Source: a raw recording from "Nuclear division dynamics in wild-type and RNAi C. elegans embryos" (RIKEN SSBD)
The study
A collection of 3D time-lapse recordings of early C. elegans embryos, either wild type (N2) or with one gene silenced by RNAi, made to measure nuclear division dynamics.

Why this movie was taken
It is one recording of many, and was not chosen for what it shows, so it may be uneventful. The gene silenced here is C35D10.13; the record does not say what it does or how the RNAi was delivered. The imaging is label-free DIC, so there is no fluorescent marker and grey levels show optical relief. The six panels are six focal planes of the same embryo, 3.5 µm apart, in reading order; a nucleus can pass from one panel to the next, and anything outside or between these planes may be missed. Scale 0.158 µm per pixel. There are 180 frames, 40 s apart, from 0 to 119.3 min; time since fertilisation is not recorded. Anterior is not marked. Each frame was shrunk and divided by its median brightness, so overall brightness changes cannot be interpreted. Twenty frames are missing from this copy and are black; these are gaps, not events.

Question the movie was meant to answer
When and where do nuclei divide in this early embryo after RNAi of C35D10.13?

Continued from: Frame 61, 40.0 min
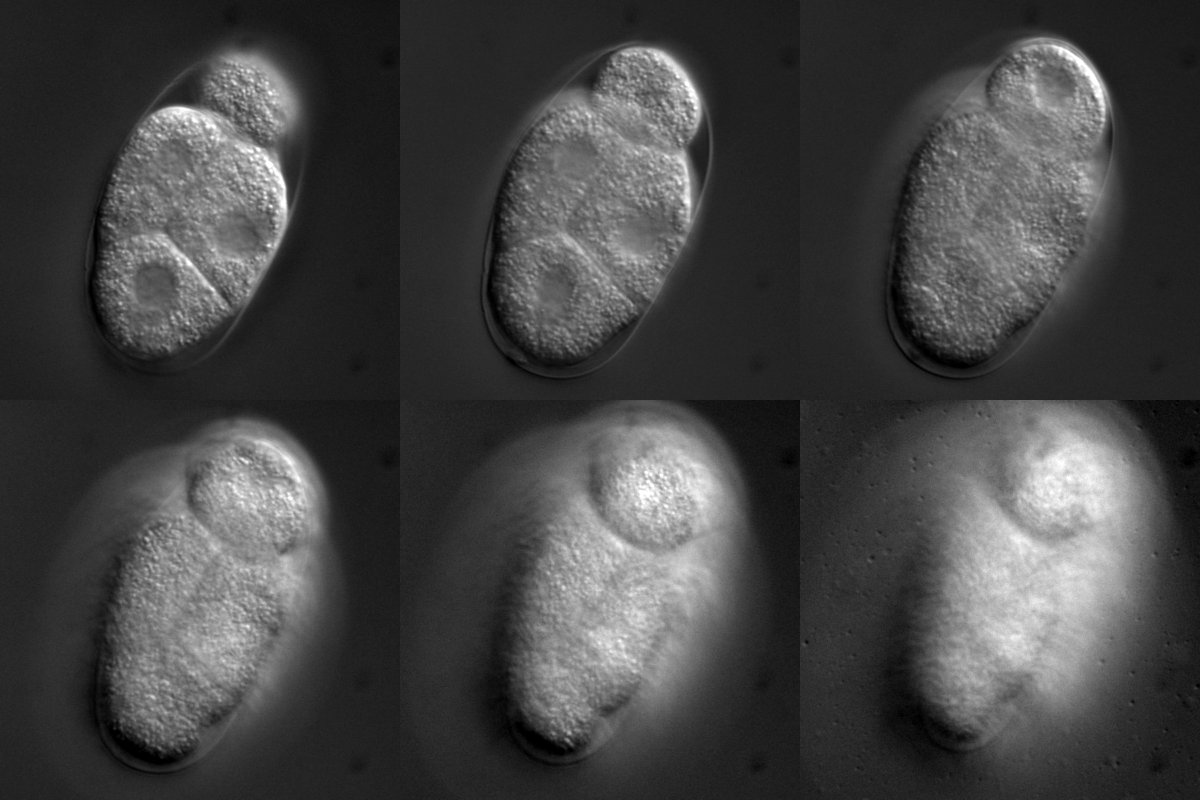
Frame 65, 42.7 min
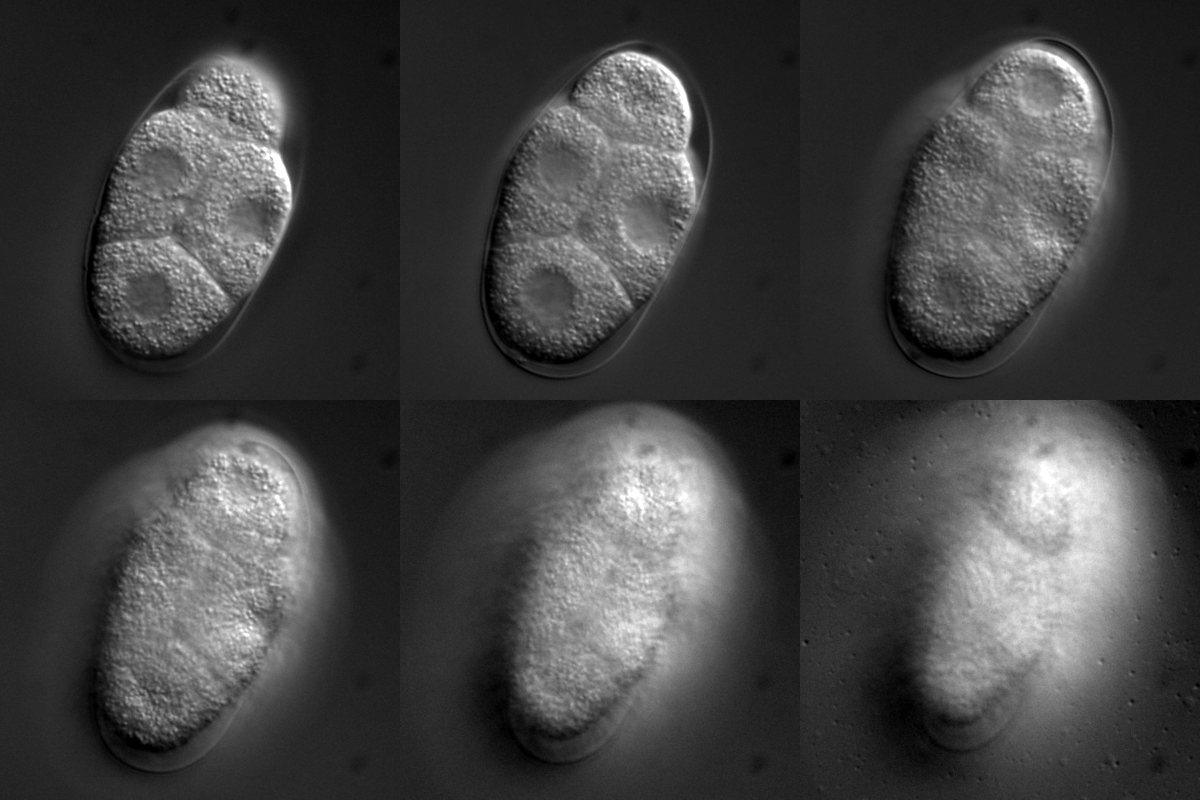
The four cells remain in interphase, and their nuclei are still swelling, probably as import and DNA replication prepare them for the next mitosis. EMS's nucleus changes most, from a vague patch at 40.0 min to a well-bounded disc by 42.0 min. ABa's and ABp's nuclei also widen and clear, and ABa's now shows in a deeper panel as well, consistent with growth in three dimensions, though a small shift in depth could contribute. No cell has lost its nuclear outline or begun a furrow.

P2 is now joining the compaction that its neighbours underwent earlier. From about 41.3 min its sphere flattens against ABp and EMS, the cleft beside it shrinks, and by 42.7 min it fills more of the shallow planes while its round outline fades from the deeper ones. Falling cortical tension and spreading adhesion probably drive this; a shallower position may also contribute. The wider contact could favour P2's signalling to both neighbours, which is not visible here.

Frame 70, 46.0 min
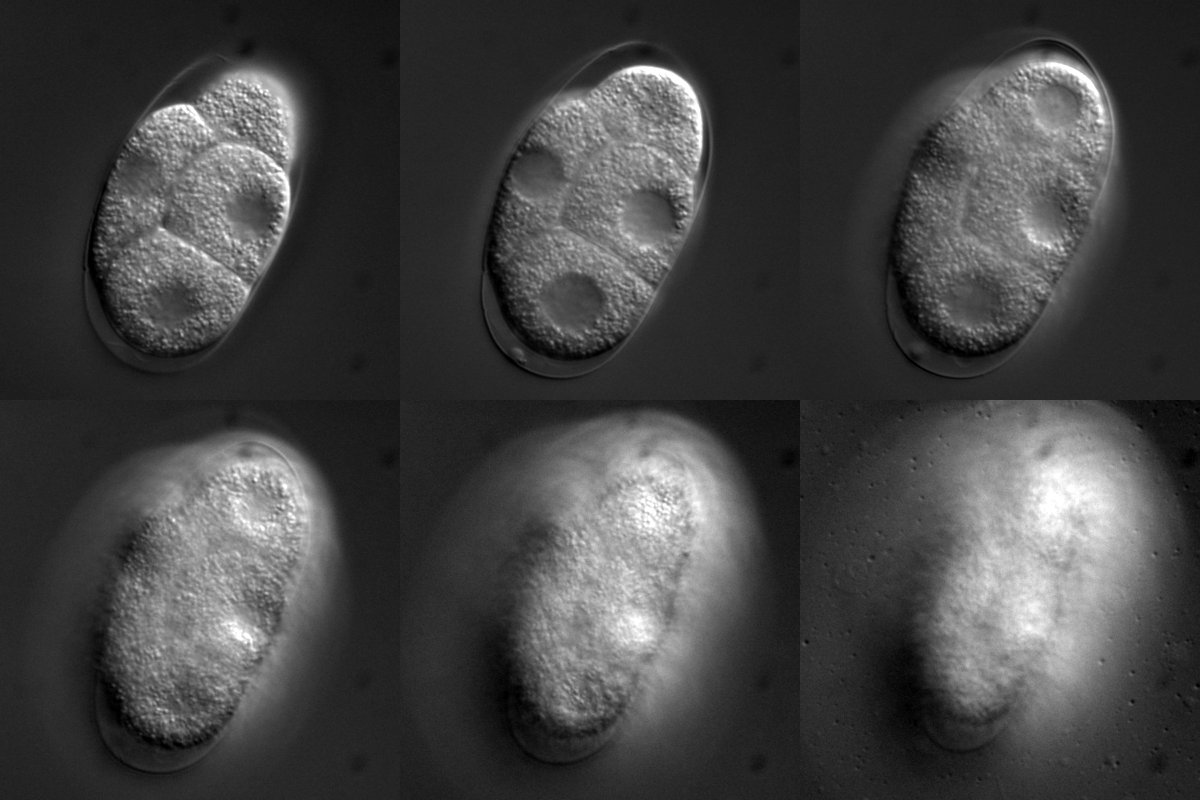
The four cells are still in interphase but probably nearing mitosis: every nucleus keeps a clear outline, and none has become a spindle zone. ABa's nucleus and the larger flank nucleus have grown into broad, sharply bounded discs, consistent with continued import late in the cycle. P2's nucleus also clears, mainly in the deeper planes. AB took roughly 15 min between first cleavage and its own division, so the AB daughters may soon follow, although these cycles need not match.

In the flank cell beside P2's open cleft, the nucleus drifts gradually toward the outer cortex. Microtubule forces on its centrosomes could move it, but its neighbour also bulges inward, giving their shared border a convex curve by 46.0 min, and may simply displace it. That bulge could be early mitotic rounding or a change in adhesion.

P2's compaction continues: its cleft with the larger-nucleus flank cell has largely filled in, while the opposite one persists. No division timing can yet be compared.

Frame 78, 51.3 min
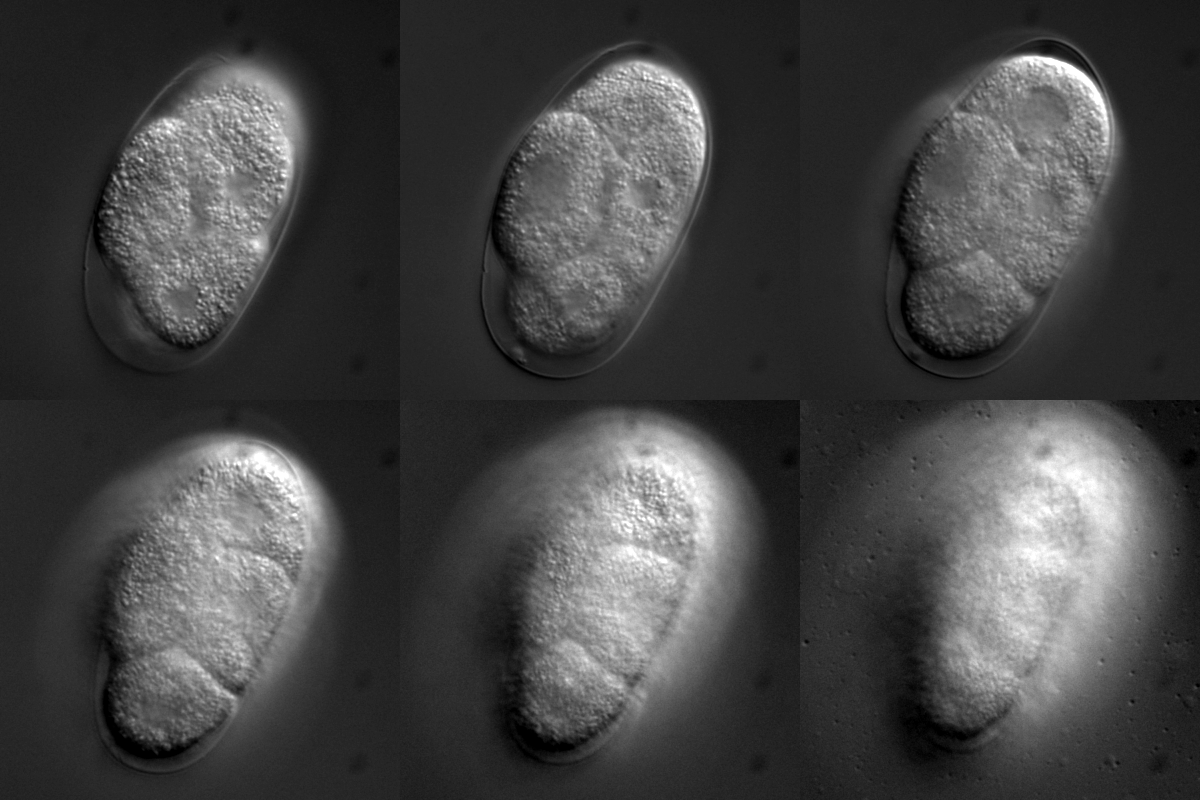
ABa and ABp, the flank cell with the larger nucleus, have divided nearly together, probably making six cells. That synchrony supports their shared AB origin and identifies the cell beside P2's cleft as EMS.

Both AB nuclei shrink to small smooth patches between about 48.0 and 49.3 min, consistent with envelope breakdown and spindles seen end-on, their poles lying at different depths. The deep planes still show no partition at 50.0 min, but by 50.7 min separate daughters occupy shallow and deep planes with new boundaries between neighbours, so cleavage took about 40 s to become visible. It comes some 18.5 min after AB's own furrow. This fits wild type's initially left-right AB divisions. ABa's deep daughter lies slightly nearer the anterior pole, perhaps the start of the chiral skew, but handedness is not established. Small shallow discs could be re-forming nuclei or spindle poles.

EMS has rounded up, and its nucleus has become a broad, blurred smooth area, probably mitotic entry. P2 keeps a clear nucleus. The expected AB, EMS, P2 order therefore seems preserved after this RNAi.

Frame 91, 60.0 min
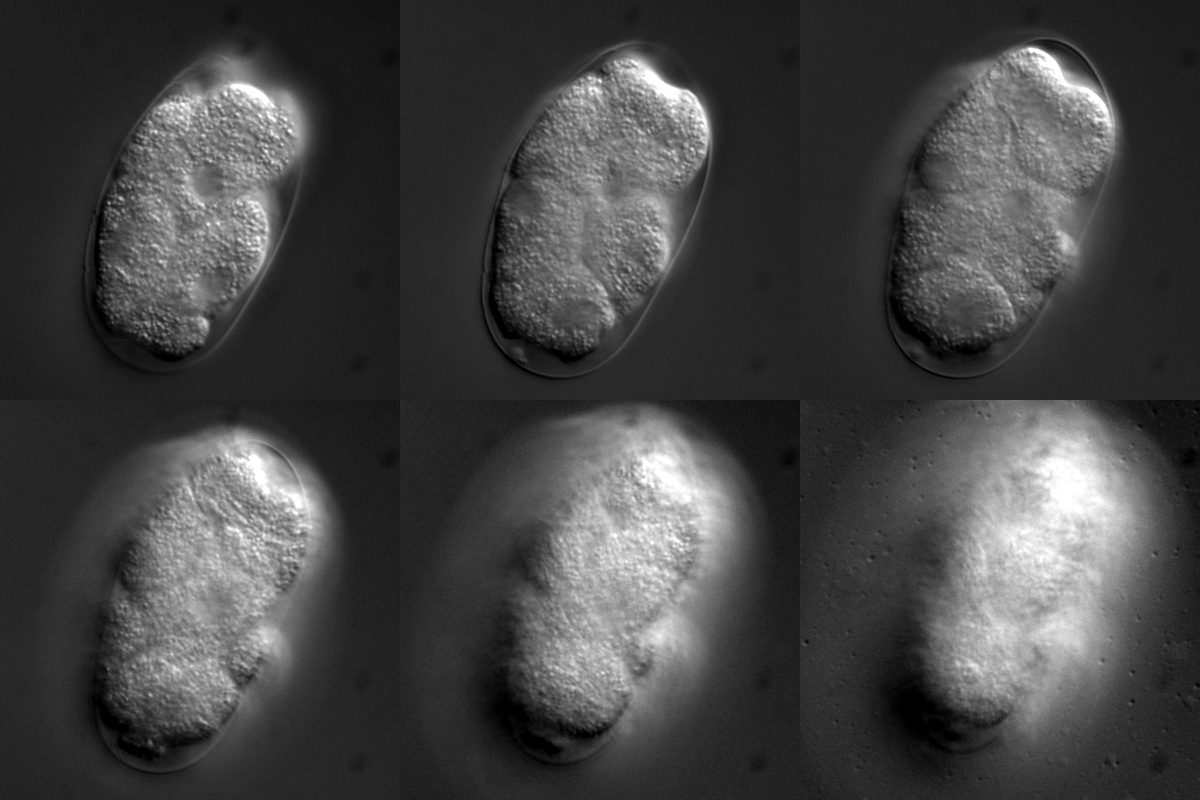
EMS has divided along the embryo's long axis, making seven cells, and P2 is now cleaving to make the eighth. EMS's rounded body lengthens toward both poles by 54.0 min, and at 54.7 min a ventral cleft sets off two lobes, E next to P2 and MS anterior to it. EMS thus cleaves about 4 min after the AB daughters. In wild type, P2's Wnt and MES-1/SRC-1 signals align this spindle; the axis fits intact signalling but does not test E fate.

The AB daughters have rounded apart, and the shallow ABa and ABp daughters show re-formed nuclei. From 57.3 to 60.0 min the deep ABa daughter holds the anterior pole and spreads into shallower planes, its nucleus ringed by bright granules, while its shallow sister moves dorsally. EMS elongation, cortical flows and shell confinement could drive this exchange; the more anterior cell is probably ABal.

P2 keeps a broad nucleus at 57.3–58.0 min and loses its edge by 59.3 min, consistent with mitotic entry. By 60.0 min a notch cuts its outer surface, setting off a lobe at the posterior pole. P2 therefore furrows about 5 min after EMS, in the expected order.

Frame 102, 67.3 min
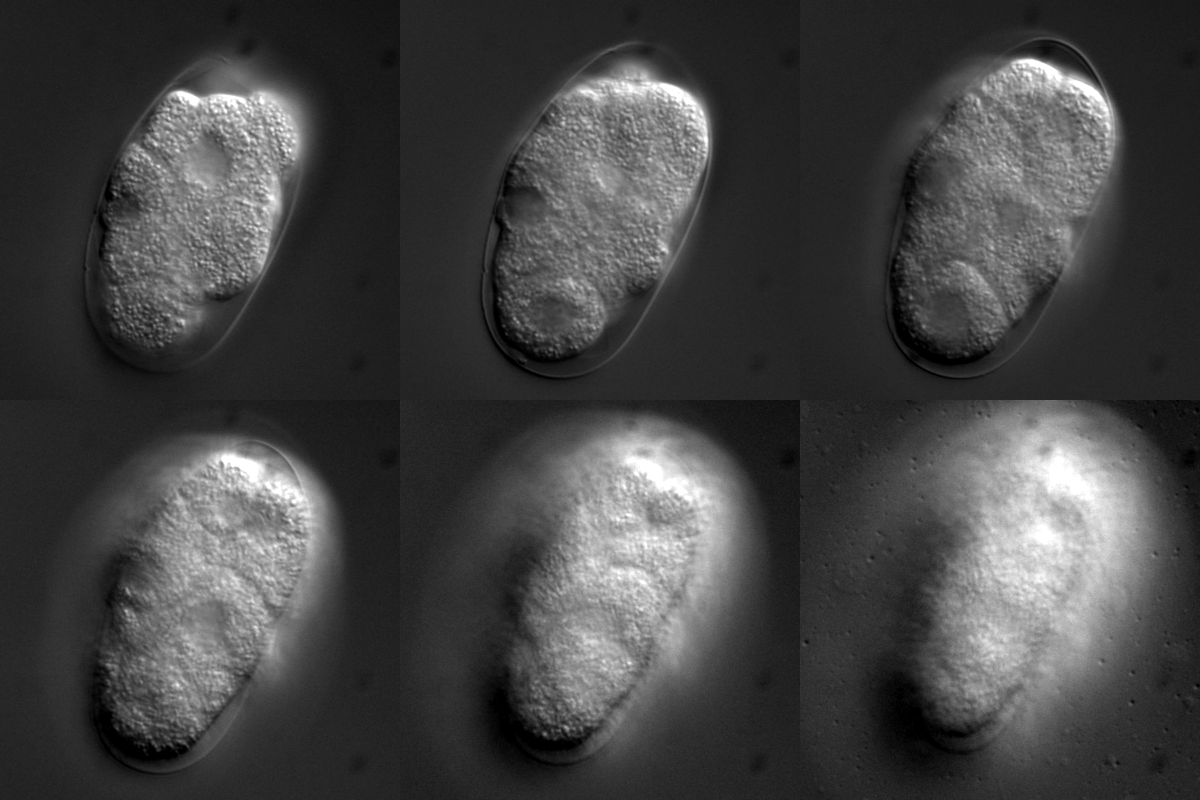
P2 completes its unequal cleavage, and the eight-cell embryo settles into interphase. By 60.7 min a small cell sits at the posterior pole beside a larger, dorsal sister, so they are probably P3 and C. The size difference and position fit the germline precursor being set apart from its somatic sister by an off-centre spindle, although the spindle itself was not seen.

The other cells rebuild and enlarge their nuclei, probably by import. The shallow ABp daughter's nucleus grows into a broad disc. Two discs stand out on the ventral flank from about 61 min, the shallower and more anterior probably MS, the deeper and more posterior probably E. A further disc becomes distinct in a deeper, more central cell, probably the other ABp daughter.

The posterior clefts, deep until about 62.6 min, fill in by 67.3 min, consistent with falling cortical tension and adhesion after mitotic rounding, and P3 recedes from the shallow planes. At the anterior pole, the ABa daughter keeps an oval smooth nucleus ringed by granules, without a furrow, so it is in interphase too.

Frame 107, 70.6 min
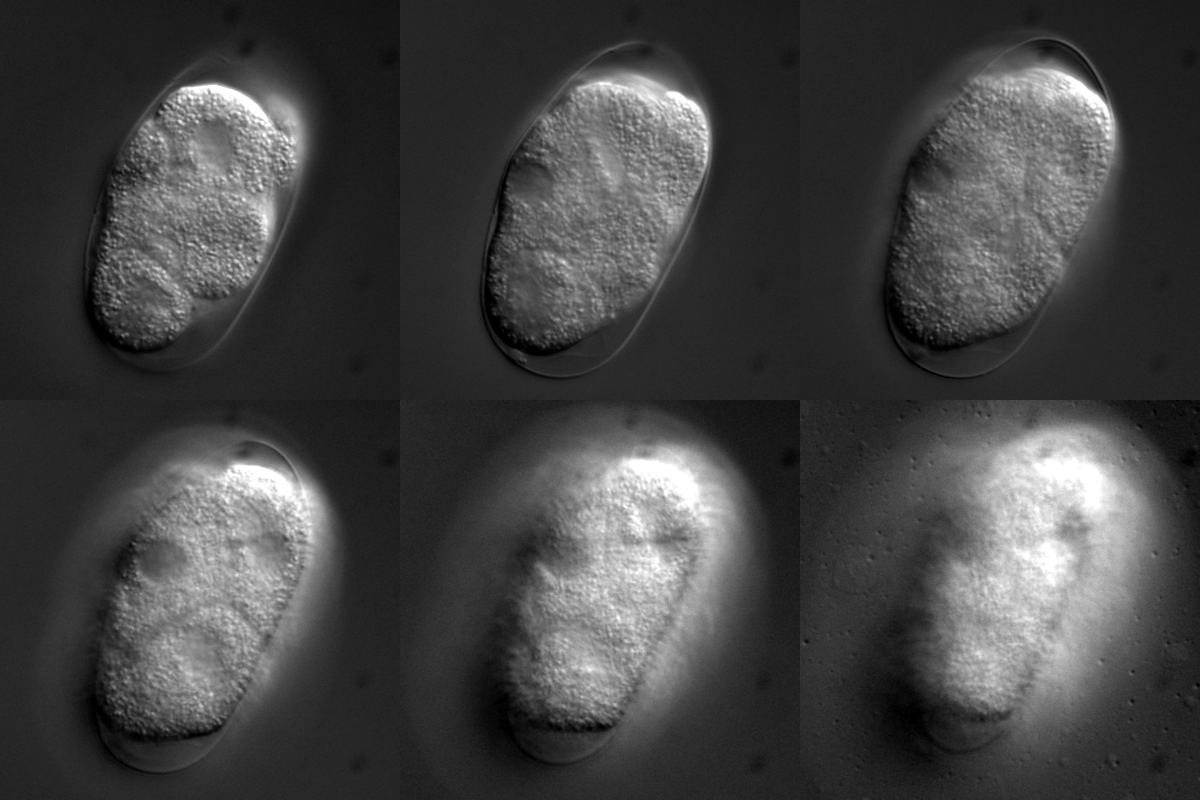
The embryo is repacking in interphase, and its anterior ABa daughter is moving toward the shallow side. That cell's granule-ringed nuclear zone shifts from the second and third planes to the first two by 70.6 min, while its round outline disappears from the third. The shallow ABp nucleus stays in its plane, so a uniform focus shift does not explain this. Deeper neighbours spread into the vacated space, and the anterior surface flattens away from the shell. Adhesion and cortical tension probably squeeze the cell aside, though mitotic elongation in depth remains possible.

Posteriorly, the remaining notches smooth out by about 68.6 min as cells press together. In a deeper plane, nuclei become clear on opposite flanks from 68.6 min, ventrally probably E's and dorsally probably C's. MS keeps its nucleus in a shallower ventral plane.

No AB daughter has cleaved, although about 20 min have passed since their birth; two wild-type embryos recorded the same way divided again after about 15 min. The AB cycle is therefore running long here, for a reason these images do not show.

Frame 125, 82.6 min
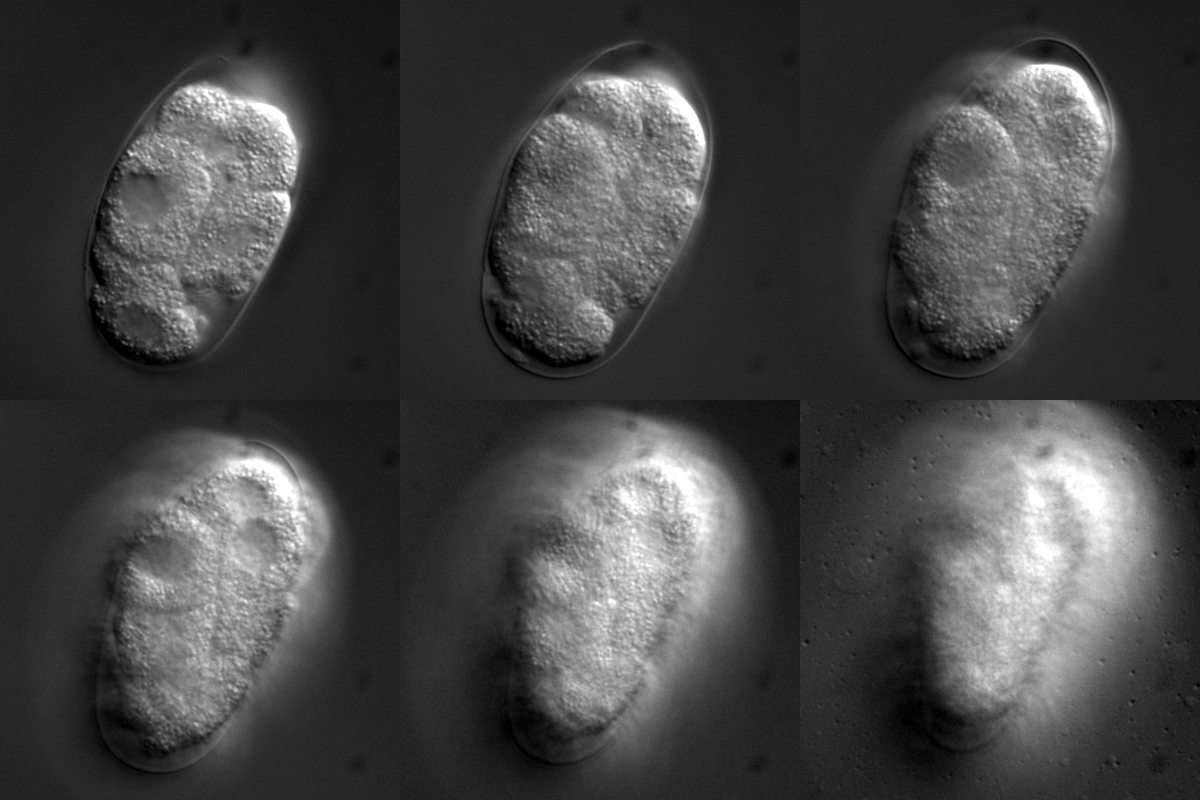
The AB lineage has entered its next cleavage round, later than in wild type. The granule-ringed ABa daughter elongates by 75.3 min, is notched at 76.0 min and has two lobes at 76.7–77.3 min, so it has probably cleaved; a clear nucleus is back at the anterior pole by 82.0 min. The shallow ABp daughter's nucleus broadens into a diffuse zone as that cell rounds by 76.6 min, and by 80.6 min a cleft separates two lobes near the posterior end. A deep cell, probably another AB daughter, rounds by 74.6–76.6 min and has lost its circular outline by 79.3 min. The dorsal flank is also subdivided by 82.6 min, so a further neighbour may have cleaved.

These cleavages begin about 26 min after the AB daughters were born, against about 15 min in two wild-type embryos and 16 min in another embryo given the same RNAi. Silencing alone therefore does not explain the delay; temperature or imaging stress are possible causes.

Two ventral cells at different depths, probably MS and E, keep large interphase nuclei at both 76.6 and 82.6 min. They lag the AB cells, as these lineages do in wild type.

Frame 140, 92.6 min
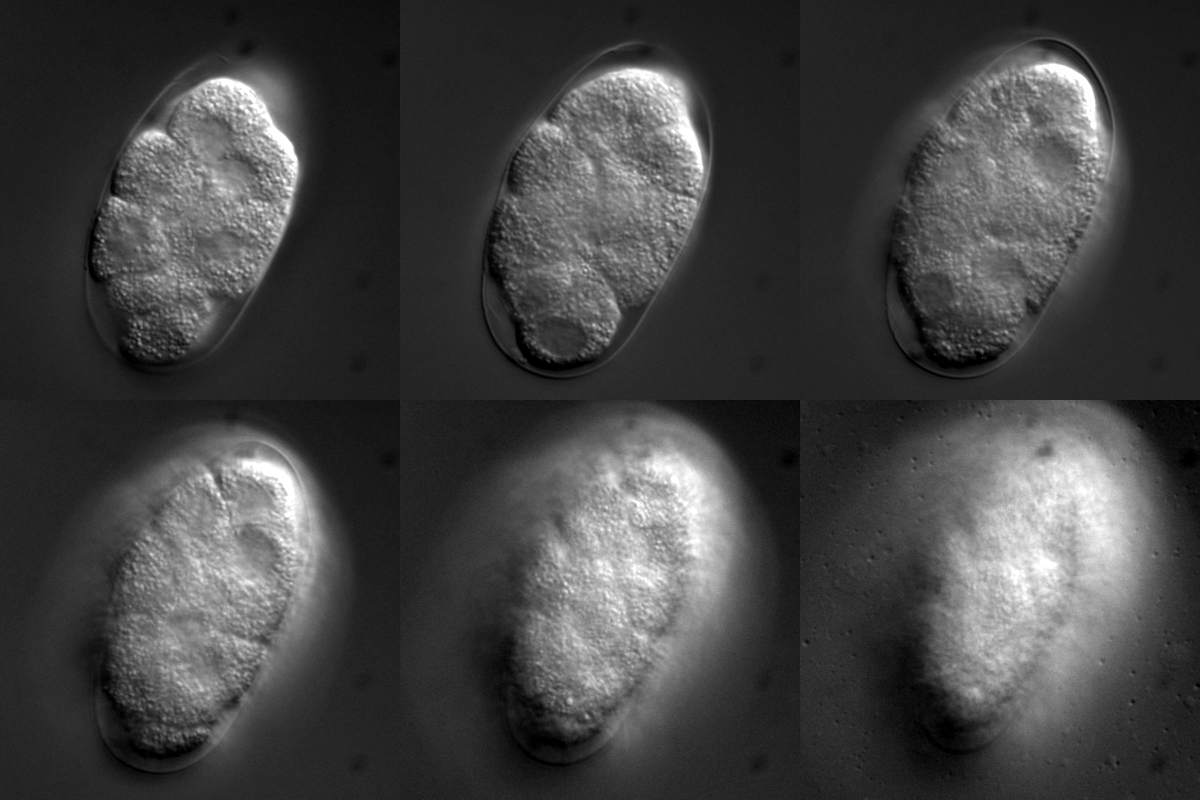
The two ventral cells that still had interphase nuclei at 82.6 min, probably MS and E, have now entered mitosis. The deeper, more posterior one, probably E, rounds into a sharp sphere at 84.0 min, then loses its nucleus and outline by 88.0 min. A new boundary beside a smooth disc near its old posterior edge by 92.6 min suggests cleavage, though no furrow was seen. The shallow one, probably MS, blurs its nucleus at 84.0–85.3 min and then holds a smooth zone stretched along the embryo's long axis to 89.3 min, consistent with a spindle. A ventral cleft between two lobes at 90.6 min marks probable cytokinesis, and a nucleus is probably re-forming in the anterior lobe. That both follow the AB round by roughly ten minutes fits their lineage, which position alone cannot prove.

The AB cells toward the posterior have rebuilt nuclei. Deeper, two nuclei lie together at the dorsal-posterior end at about 85–89 min, the polar one probably P3's and its neighbour, which becomes very broad by 92 min, probably C's.

The anterior polar nucleus stays intact and appears one plane deeper by 92.6 min, while a separate, deeper disc ventral to it is probably its AB sister's.

